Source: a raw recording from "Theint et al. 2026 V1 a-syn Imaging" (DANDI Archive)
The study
Lewy body dementias involve alpha-synuclein aggregates in cortical neurons and impaired visual perception. Thy1-jRGECO1a mice received alpha-synuclein pre-formed fibrils, which seed aggregates, or a control solution in primary visual cortex (V1), and were imaged awake through a cranial window over the following months. The authors ask how the pathology affects spontaneous and visually evoked activity.

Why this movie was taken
It is one of many recordings made to compare activity across mice, times and visual conditions. It shows upper-layer V1 of an awake head-fixed mouse facing a black screen, 6 months after injection; whether it received fibrils or control is not stated. Left: two-photon jRGECO1a fluorescence, which brightens when neurons and their processes fire; aggregates are not reported. Right: dF/F of the same field against each pixel's 30th percentile, black 0% to white +60%; faint flickering grain is photon noise. Pixels 1.1 µm. The excerpt is 150 frames over 59.6 s, about 0.4 s apart, each averaging 4 raw frames taken at 10 Hz, so fast events are blurred. Frames are rigidly aligned; motion in depth and bleaching are uncorrected. No stimulus is given.

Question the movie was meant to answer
What spontaneous activity do neurons and processes in this field show, where and how often?

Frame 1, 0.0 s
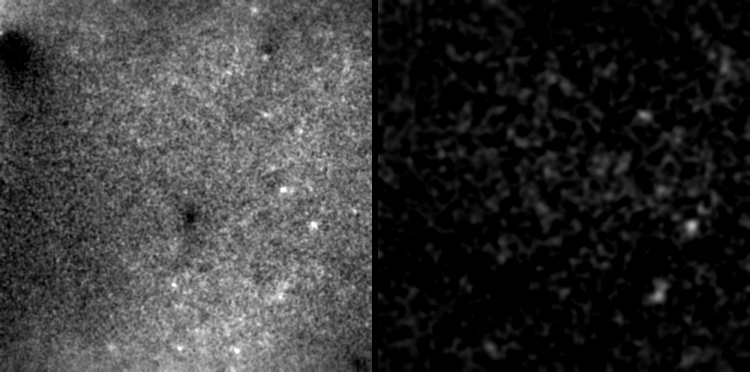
The field is a thin optical section through upper-layer V1, where dendrites and axons of cortical neurons intermingle. In Thy1 lines the indicator is carried mostly by excitatory pyramidal cells. When these cells fire, voltage-gated channels admit calcium, and in dendrites NMDA receptors add more at active synapses. jRGECO1a binds this calcium and brightens, then dims as pumps and buffers clear it; in cell bodies of Thy1-jRGECO1a mice the signal halves in about 0.11-0.18 s [PMC6181368], so an event that ends can vanish between two of these frames. With only a black screen in view, firing should mostly reflect recurrent cortical activity, thalamic input and behavioural state. The recording samples that spontaneous activity; alpha-synuclein could alter it through synapses or excitability, but this animal's treatment is unknown and no aggregates are reported.

At this moment the tissue is mostly quiet. Diffuse neuropil fills the section with no clearly outlined cell bodies, so the plane probably lies in layer 1 or a soma-poor part of layer 2. Small bright puncta are probably dendrites crossing the plane, axonal boutons, or indicator stored in lysosomes, which it does in these mice [PMC6181368]; the dark gaps are probably blood vessels, which lack indicator. Three puncta on the side away from the large dark vessel stand about 30-40% above baseline in dF/F, suggesting local calcium elevations, while the surrounding neuropil shows only weak, grainy signal. One frame cannot show whether they are rising or decaying.

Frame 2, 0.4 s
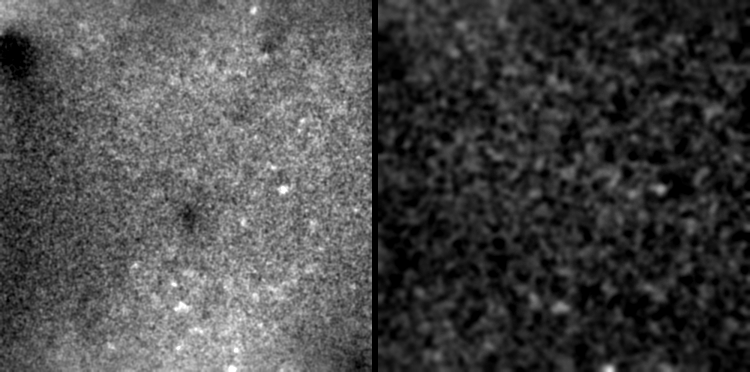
The neuropil signal rises across the whole section, from about 2% to 8% on average, while the three raised puncta lose part of their signal. A rise shared by all parts of the field suggests many dendrites and axons receiving or carrying a little common input at once, though a small fluctuation in illumination could add to it. It is slightly stronger on the large vessel's side, so a purely uniform brightness change does not explain all of it.

The three puncta raised at 0.0 s fall to roughly half to two thirds of their earlier dF/F but stay above the grain, and others stand out, chiefly at the near edge of the section. Single processes therefore follow their own time courses while the neuropil around them rises. The fine fixed texture of the tissue keeps its contrast, so a shift in depth is not needed to explain the change, although one frame cannot exclude a small one for any single punctum.

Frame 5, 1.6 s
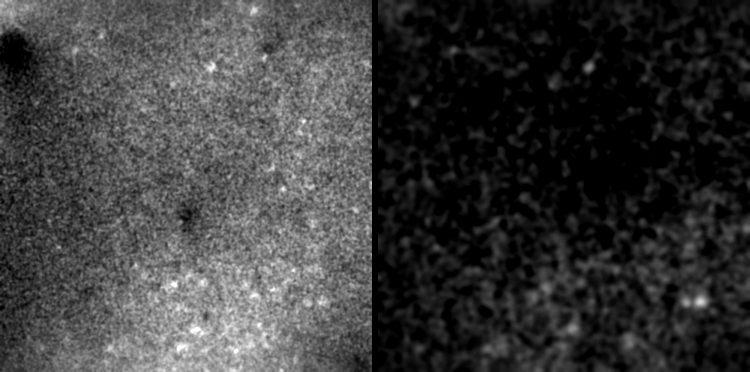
The neuropil becomes uneven. In the half of the section away from the near edge, it falls back to about 2-3% by 1.2 s, ending the broad rise at 0.4 s. In the half toward the near edge, on both sides of the central vessel, it stays at about 6-8%. Dendrites and axons there may share local input that the rest of the section lacks. A slight tilt of the tissue is conceivable, but the fixed texture does not clearly degrade.

The best candidate for activity is a pair of adjacent puncta beyond the central vessel. One brightens at 1.2 s and reaches nearly 50% at 1.6 s, when its neighbour joins at about 35%. They could be boutons or spines of one process filling with calcium together, though neither has yet shown a decay. A third punctum nearby, raised since 0.0 s, peaks at about 40% at 0.8 s and falls to about 16% by 1.6 s. Because jRGECO1a in these mice halves within about 0.2 s, so gradual a fall suggests that its firing tails off rather than stops at once.

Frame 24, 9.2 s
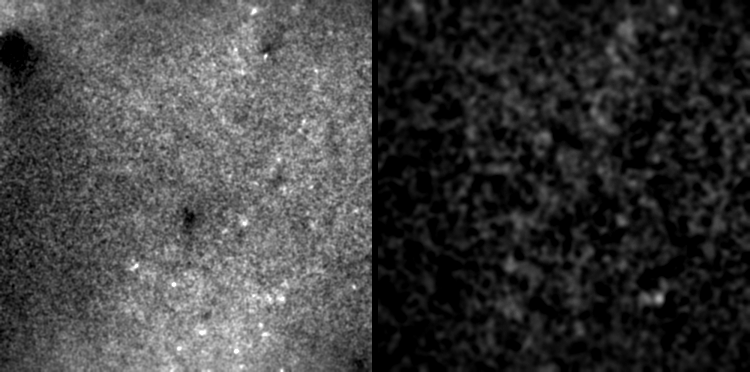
Single processes fire in turn at scattered places, some of them repeatedly. A process beside the central vessel is the most active: its punctum climbs from 5.6 s to the top of the dF/F scale (at least 60%) at 6.4 s, drops below 20% at 7.2 s, fires again to the top at 8.4 s and is still about 20% at 9.2 s. Two separated peaks at one spot suggest a bouton or dendrite firing two bursts.

The neuropil rises briefly to about 7% at 3.6 s, more on the large vessel's side, then is nearly silent at 4.4-4.8 s. In that silence a process between the large vessel and the top-edge vessel lights to about 50% at 4.8-5.2 s, and another at the near edge reaches the top of the scale at 5.2 s, so single processes need no broad activation to fire.

Beyond the central vessel the pair seen at 1.6 s is back at baseline by 2.8 s. Three other puncta there each light twice: one at 3.6 and 8.0 s, one near the near edge at 4.0 and more strongly at 7.6 s, and the one raised at 0.8 s again at 7.2 s and more weakly at 9.2 s. Their different timing argues against one movement of the tissue bringing them all into view.

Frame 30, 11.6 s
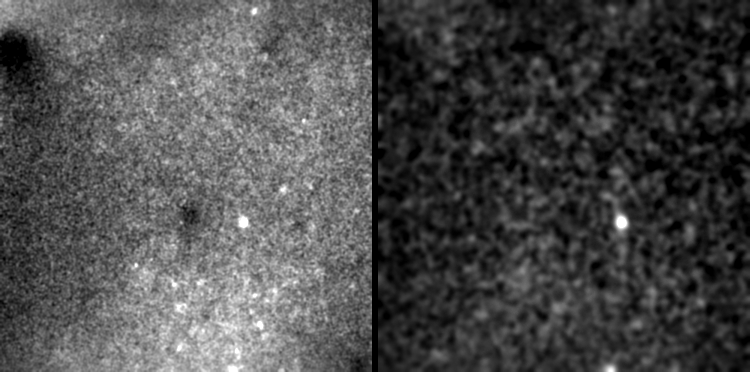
The small process beside the central vessel that was active at 6.4 and 8.4 s fires again, strongly. Its punctum is only modestly raised at 10.4-10.8 s (about 15-25%), then reaches the top of the dF/F scale (at least 60%) by 11.2 s and stays there at 11.6 s. Because the indicator in these mice halves within about 0.2 s, a signal held for two averaged frames suggests calcium entering through a burst of spikes or repeated synaptic input rather than one spike. It is probably a bouton or a dendrite crossing the plane, and three strong events at one spot make it a repeat firer.

The neuropil, quiet at 10.4-10.8 s, rises to about 9% across the whole section at 11.6 s, somewhat more toward the near edge, and a second punctum lights strongly at that edge. The process began firing a frame before this broad rise, so the two need not share a trigger. Shared cortical or thalamic input is the simplest reading of the neuropil rise; the fixed tissue texture keeps most of its contrast, which leaves little room for a large movement in depth.

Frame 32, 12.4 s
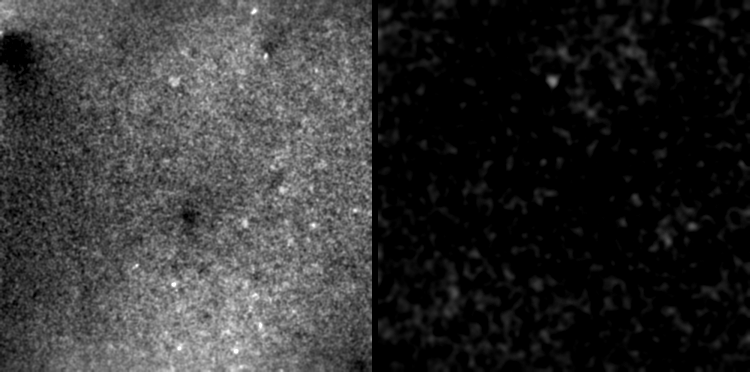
The strongly active process beside the central vessel stops firing and clears its calcium, completing the event that began at 11.2 s. Its punctum is still about 50% above baseline at 12.0 s and is back near baseline in dF/F by 12.4 s, yet stays faintly visible in raw fluorescence, so the process has probably not left the plane. A fall within one frame is what jRGECO1a should show once firing ends, since its signal halves in about 0.11-0.18 s in these mice [PMC6181368]. The whole event lasts about 1 s. The near-edge punctum collapses between 11.6 and 12.0 s, which fits the same quick clearance after a shorter burst.

The neuropil falls from about 9% to 7% and then to 1% at 12.4 s, almost everywhere, as the end of a brief shared input would produce. The fixed texture of the tissue is as distinct at 12.4 s as at any time, which speaks against a depth shift as the cause. A process between the large vessel and the top-edge vessel, the one active at 4.8-5.2 s, brightens moderately at 12.4 s, alone in the quiet field.

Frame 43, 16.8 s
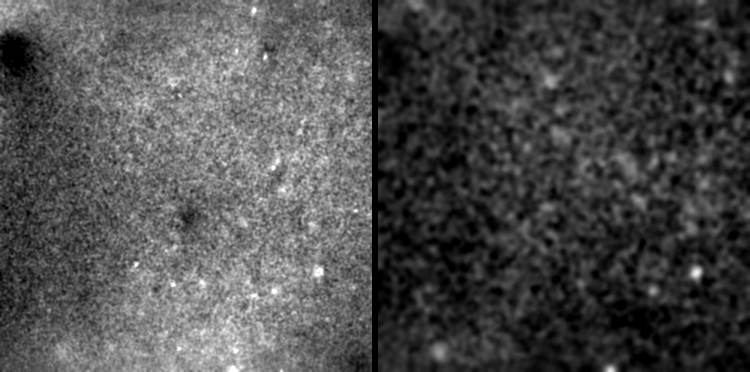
The neuropil swings from near silence at 13.2-13.6 s through a weak rise at 14.4-14.8 s, settles below 2% at 15.6 s, then rises to about 10% across nearly the whole section at 16.8 s, its strongest so far. Shared cortical or thalamic input, perhaps tied to a change in arousal, could load many dendrites and axons with calcium together. The tissue texture is nearly unchanged at 16.8 s, so movement in depth is not a good explanation of that rise.

Single processes stand out above this. A punctum at the edge opposite the large vessel appears at 13.6 s, reaches the top of the dF/F scale at 14.0 s and fades stepwise to baseline by 15.2 s, like a burst that tails off; the fixed texture is slightly weaker at 13.2-14.4 s, so a small movement could contribute here. Beyond the central vessel, the spot that lit at 3.6 and 8.0 s climbs from about 25% at 14.8 s to over 50% at 16.8 s, suggesting sustained or accelerating firing. The process between the large and top-edge vessels falls silent by 13.2 s and starts again at 16.8 s. A near-edge punctum flashes for one frame at 12.8 s.

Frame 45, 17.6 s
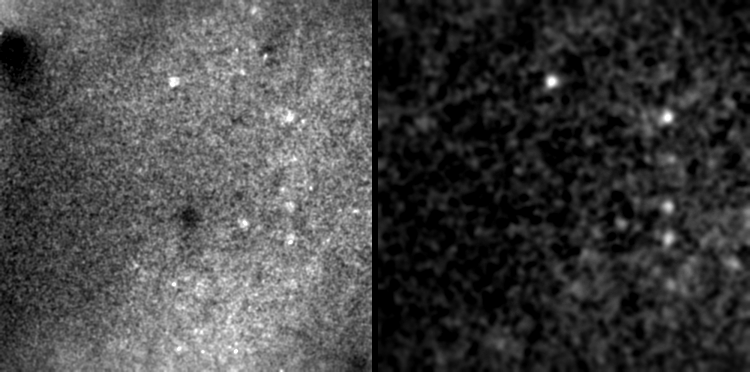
A row of small puncta beyond the central vessel brightens together: three strongly and two weakly, along a nearly straight line spanning more than 100 µm. The three strong ones are already at about 30% at 17.2 s and reach about 50-60% at 17.6 s. This pattern is what boutons strung along one axon would show if a burst of spikes opened calcium channels in each. No shaft is visible between them, so the single-axon reading is a guess, and dendritic spots or neighbouring fibres sharing input remain possible.

The process between the large vessel and the top-edge vessel climbs from 16.8 through 17.2 to the top of the scale at 17.6 s, which suggests calcium building up in a process that fires repeatedly. The repeat firer beside the central vessel also lights, to about 45% at 17.2 s, and weakens by 17.6 s.

The neuropil meanwhile declines only gradually, from about 10% to 7%, so the row stands out against a falling shared signal. The punctum that climbed until 16.8 s loses half its signal by 17.2 s and more by 17.6 s, a pace that fits calcium clearance once its firing slackens.

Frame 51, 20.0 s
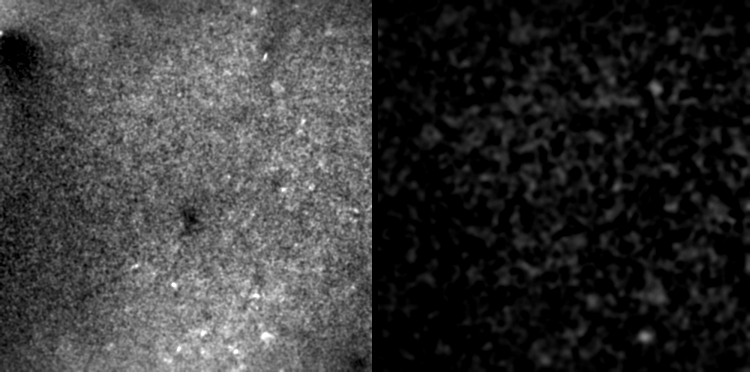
A process at the near edge, in the neuropil beyond the central vessel, gives the longest strong event here. Its punctum is near baseline at 18.0 s, at the top of the dF/F scale at 18.4 and 18.8 s, still about 58% at 19.2 s, then dims stepwise to about 30% at 20.0 s. Calcium clearance alone would be over within a frame or two, as jRGECO1a halves in about 0.11-0.18 s in these mice [PMC6181368], so a bouton or dendrite probably keeps firing at a waning rate for more than a second. It lit earlier at 7.6 s, which makes it another repeat firer. A punctum near the large vessel rises from 18.0 s, peaks at 18.8 s near 50% and fades by 19.6 s.

The row of puncta fades at unequal rates: two are near baseline at 18.0 s while the third still shows about 35%. Falls this fast are ordinary for this indicator. One member of the row then lights alone at 19.6 s, to about 40%, which counts against all of them being boutons of a single axon. The neuropil rises again to about 6-7% at 18.4-18.8 s, then quietens to about 2.5% by 20.0 s.

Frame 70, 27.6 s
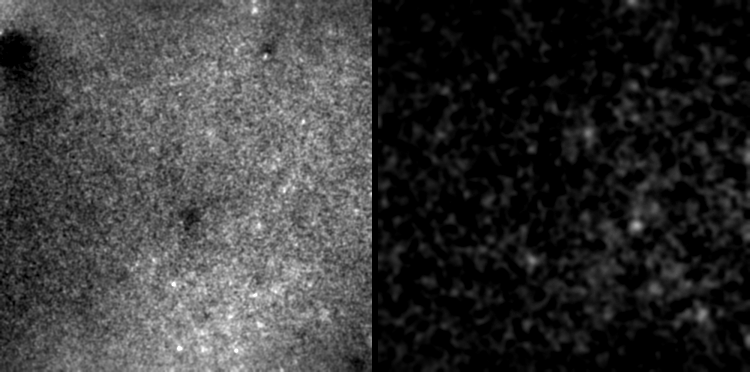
Single processes keep producing brief calcium signals, between two broad but weak neuropil rises. The best-supported event lies beyond the central vessel, toward the edge opposite the large vessel, at the spot that lit at 3.6, 8.0 and 16.8 s. Its punctum rises at 24.4 s, reaches the top of the dF/F scale at 24.8 s, stays near 30% with a second rise to about 40% at 26.0 s and is at baseline by 26.8 s. A bouton or dendrite firing repeatedly for about 2 s explains this better than one spike. A second process, on the near side of the central vessel, climbs from 24.0 s to the same height at 24.8 s and is nearly quiet a frame or two later, so the two share a peak but not a time course.

The repeat firer beside the central vessel lights at 20.8-21.6 s. Another, close by but distinct, lights at 27.6 s, so these are probably two processes rather than one refiring.

The neuropil is quietest at 22.4 s, rises to about 8% across all parts of the section at 23.2 s, and does so again at 26.8 s. Each rise lasts about one or two frames, as a short pulse of shared input would.

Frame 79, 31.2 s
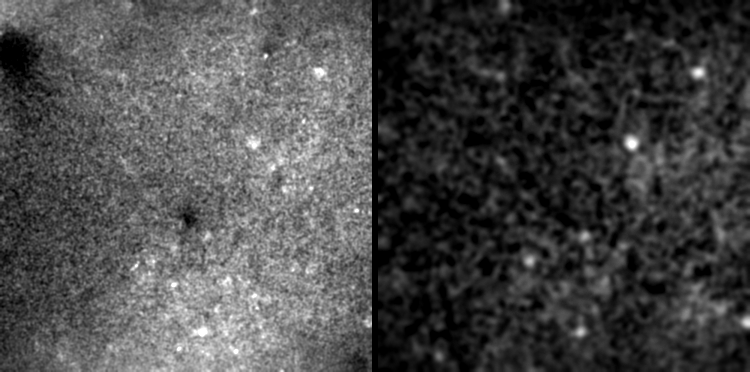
Several processes fire brief, separate calcium transients, and broader neuropil activation follows only at the end. The punctum that lit just past the central vessel at 27.6 s reaches the top of the dF/F scale at 28.0 s and is mostly gone by 28.4 s. Another, toward the edge opposite the large vessel, flashes to over 50% at 28.4 s.

Two neighbouring processes between the top-edge and central vessels show clear decays. The one nearer the top edge is brightest at 29.6 s and falls to about 20% by 30.4 s; the other peaks at 30.0 s, after a weaker signal at 28.8 s, and is near baseline by 31.2 s. Their offset of about 0.4 s suggests separate inputs rather than one spike shared along an axon. A third, past the central vessel, is active for longer: it rises from 28.0 s, peaks at 28.4 and again at 30.0 s, and fades by 31.2 s, as two bursts would produce.

From 30.8 s the neuropil rises, to about 8% at 31.2 s and most on the side of the central vessel away from the large vessel, and new puncta light, three strongly. Shared input is plausible, and the tissue texture is unchanged, so depth motion is a poor explanation of this rise.

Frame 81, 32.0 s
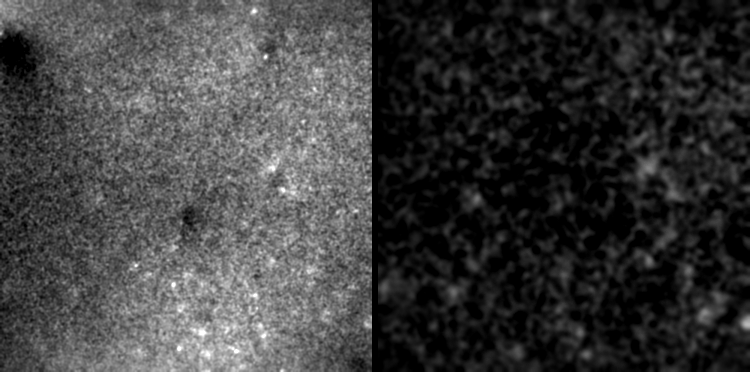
Two of the processes that lit strongly at 31.2 s clear their calcium, and the broad neuropil rise ebbs. One, between the top-edge and central vessels, is still near 50% at 31.6 s and falls to under 20% by 32.0 s. The other, nearer the edge opposite the large vessel, drops to about 34% at 31.6 s and 20% at 32.0 s. Both declines fit clearance after brief firing, somewhat prolonged by further spikes in the first.

Several puncta beyond the central vessel light only at 31.6 s, among them the third process that peaked at 30.0 s. They follow the neuropil peak by a frame, so they are more likely firing in the wake of shared input than being refocused, for the fixed texture is as distinct at 31.6 s as before. One punctum at the far edge stays at about 40-50% throughout, suggesting sustained calcium entry, though edge shifts could contribute.

The neuropil declines in steps, from about 8% to 7% to 5%, in most parts of the section. So gradual a decline is slower than the indicator itself and suggests that the shared input wanes over about a second.

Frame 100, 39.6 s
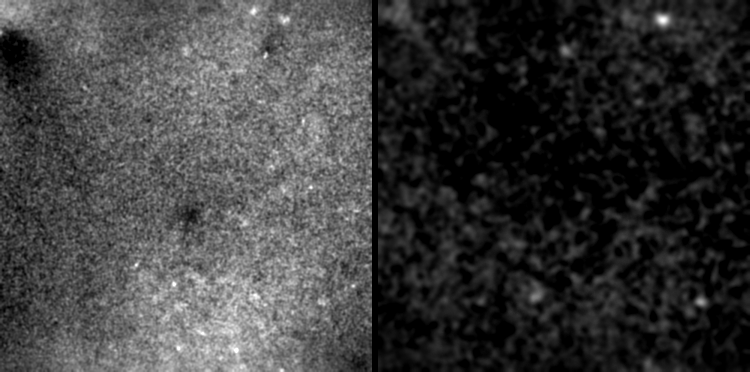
The repeat firer beside the central vessel gives the strongest signal of this interval, probably a spike burst or repeated synaptic input loading a bouton or dendrite with calcium. It fires weakly at 35.6 s, then climbs to about 40% at 38.0 s, holds the top of the dF/F scale (at least 60%) at 38.4-38.8 s and is back near baseline by 39.6 s. The neuropil rises to about 7-9% over the same 38.4-39.2 s, having also risen weakly at 33.6 s. The process leads the broad rise by a frame, as it did at 11.2 s, so it may be drawn by the same input or fire ahead of it by chance.

Elsewhere, the far-edge process that stayed bright through 32.0 s strengthens to about 55% at 32.8-33.2 s and is quiet by 34.4 s. The process nearer the top edge that fired at 29.6 s fires again at 32.4 s. A near-edge process, the one active at 18.4-20.0 s, fires at 34.4 s, is quiet at 35.2 s and fires again more weakly at 36.0 s. Beside the top-edge vessel, one spot lights at 33.2 s and more strongly from 39.2 s; the tissue texture weakens slightly at 39.6 s, so a small movement could help that second signal. Activity thus remains sparse and local.

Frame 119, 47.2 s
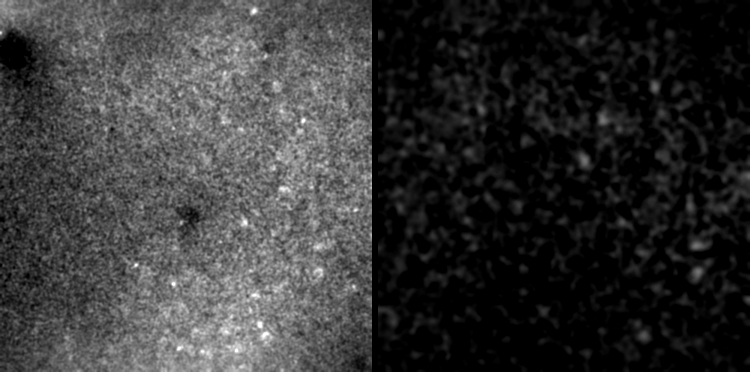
One small process beyond the central vessel, toward the edge opposite the large vessel, dominates this interval with a train of calcium events at the spot that fired at 24.8 s. It climbs from 40.8 s to the top of the dF/F scale (at least 60%) at 41.2 s, dips, rises again at 42.0 s, nearly falls silent at 43.2 s, returns almost to the top at 43.6-44.0 s and is quiet by 45.2 s. It lights weakly once more at 47.2 s, with a neighbour. The first events occur while the neuropil is near its quietest, at about 1%, so a bouton or dendrite here can burst with no detectable broad activation.

The near-edge process that fired at 34.4 s also reaches the top of the scale at 43.6 s and fades by 44.4 s. The two peaks coincide, possibly from common input, but the first process had been firing alone before. The repeat firer beside the central vessel gives only weak signals, at 44.4 s and at 45.6-46.0 s.

The neuropil rises from about 2% at 43.2 s to 7% at 44.4 s, after both processes have peaked, and drops to about 1% by 46.0 s. The process beside the top-edge vessel stays active to 40.4 s and is quiet by 41.2 s; the fixed texture is slightly weaker until 40.8 s, so clearance and a small movement remain hard to separate there.

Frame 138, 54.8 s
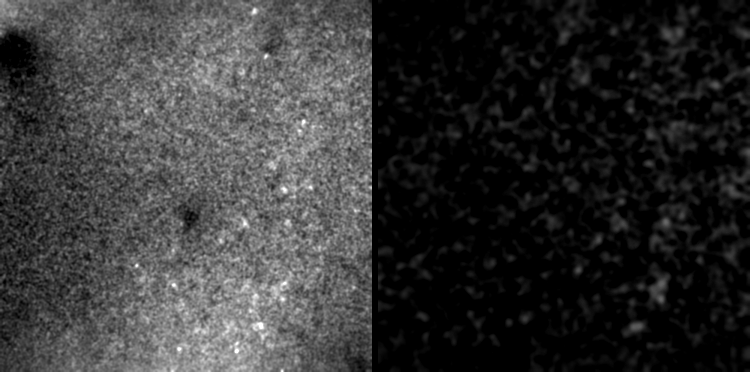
The repeat firer just past the central vessel fires strongly again, probably a short spike burst or repeated synaptic input flooding a bouton or dendrite with calcium. Its punctum is weakly raised from 48.0 s (about 15-30%), reaches the top of the dF/F scale (at least 60%) in a single frame at 49.6 s, falls to about 30% at 50.0 s and is back to baseline by 51.2 s. The neuropil is low and slowly falling meanwhile, and the tissue texture is steady, so neither a broad activation nor depth motion explains the event. The same spot fired at 6.4, 8.4, 11.2, 38.4 and 46.0 s, so it is an intermittent firer with responses of variable size.

Toward the edge opposite the large vessel, the process that fired in a train at 41-44 s brightens to about 50% at 53.6 s without the neighbour that joined it at 47.2 s, and is quiet by 54.8 s. This favours independent firing over input always shared by the pair.

The neuropil rises weakly and broadly at about 48.0 and 53.2-53.6 s, to no more than about 5%. A small cluster of spots nearer the near edge lights at 54.4 s, to about 40%, and is already fading at 54.8 s, a brief event on a scale consistent with neighbouring boutons or spines.

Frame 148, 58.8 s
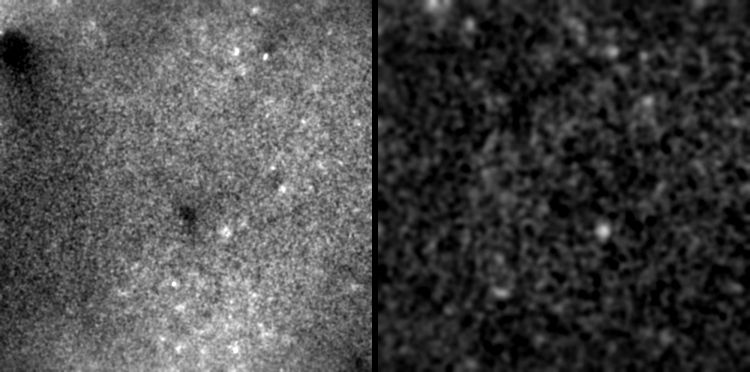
The neuropil is quiet or only weakly raised until 58.4 s, then rises to about 8% across nearly the whole section at 58.8 s. Shared cortical input or an arousal change could load many dendrites and axons together. Several puncta appear in the same frame, however, so a depth shift may contribute to what becomes visible.

The brightest of these lies just past the central vessel, at a spot with no earlier strong event. The repeat firer slightly farther out is only weakly raised at 58.0 s and shows no comparable rise at 58.8 s. The inner process may therefore be firing on its own input, but its decay has not been seen.

Earlier, a process on the large vessel's side of the central vessel lights to about 40% at 55.6 s and is nearly gone at 56.0 s. One near the top-edge vessel flashes at 56.4 s. Another, toward the edge opposite the large vessel, rises at 56.4 s to about 40% at 56.8 s with a faint fan-shaped halo, and is nearly gone by 57.2 s; it fired before at 31.2 s. One-frame or two-frame flashes fit short bursts, since the indicator clears within a frame. The near-edge cluster of 54.4-54.8 s is back near baseline by 55.2 s.

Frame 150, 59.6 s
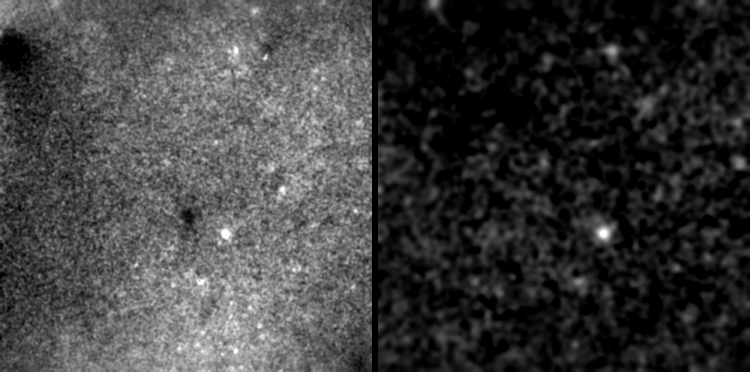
A process just past the central vessel stays bright while the surrounding neuropil falls. Its punctum remains near 40% at 59.2 s and reaches the top of the dF/F scale (at least 60%) at 59.6 s. Calcium entry outpacing clearance, through repeated spikes or synaptic input to a bouton or dendrite, would cause this. A depth shift is a stronger rival here than for earlier events, because the fixed tissue texture is at its weakest at 59.2 s, a process near the top-edge vessel and other puncta also appeared at 58.8 s and stayed, and the repeat firer farther out drops to baseline as they did so. The recording ends before any decay.

The broad neuropil rise of 58.8 s falls by half at 59.2 s and recovers only weakly. So quick a fall is within the speed of the indicator and fits the end of a short shared input, though movement may add to it.

Over the minute, this field shows sparse, largely asynchronous signals in single processes, several of which fire repeatedly at one spot, together with about eleven brief, weak neuropil rises of 6-10% that span the section. Nothing approaches a strong field-wide burst. How fibrils might affect this cannot be judged here.

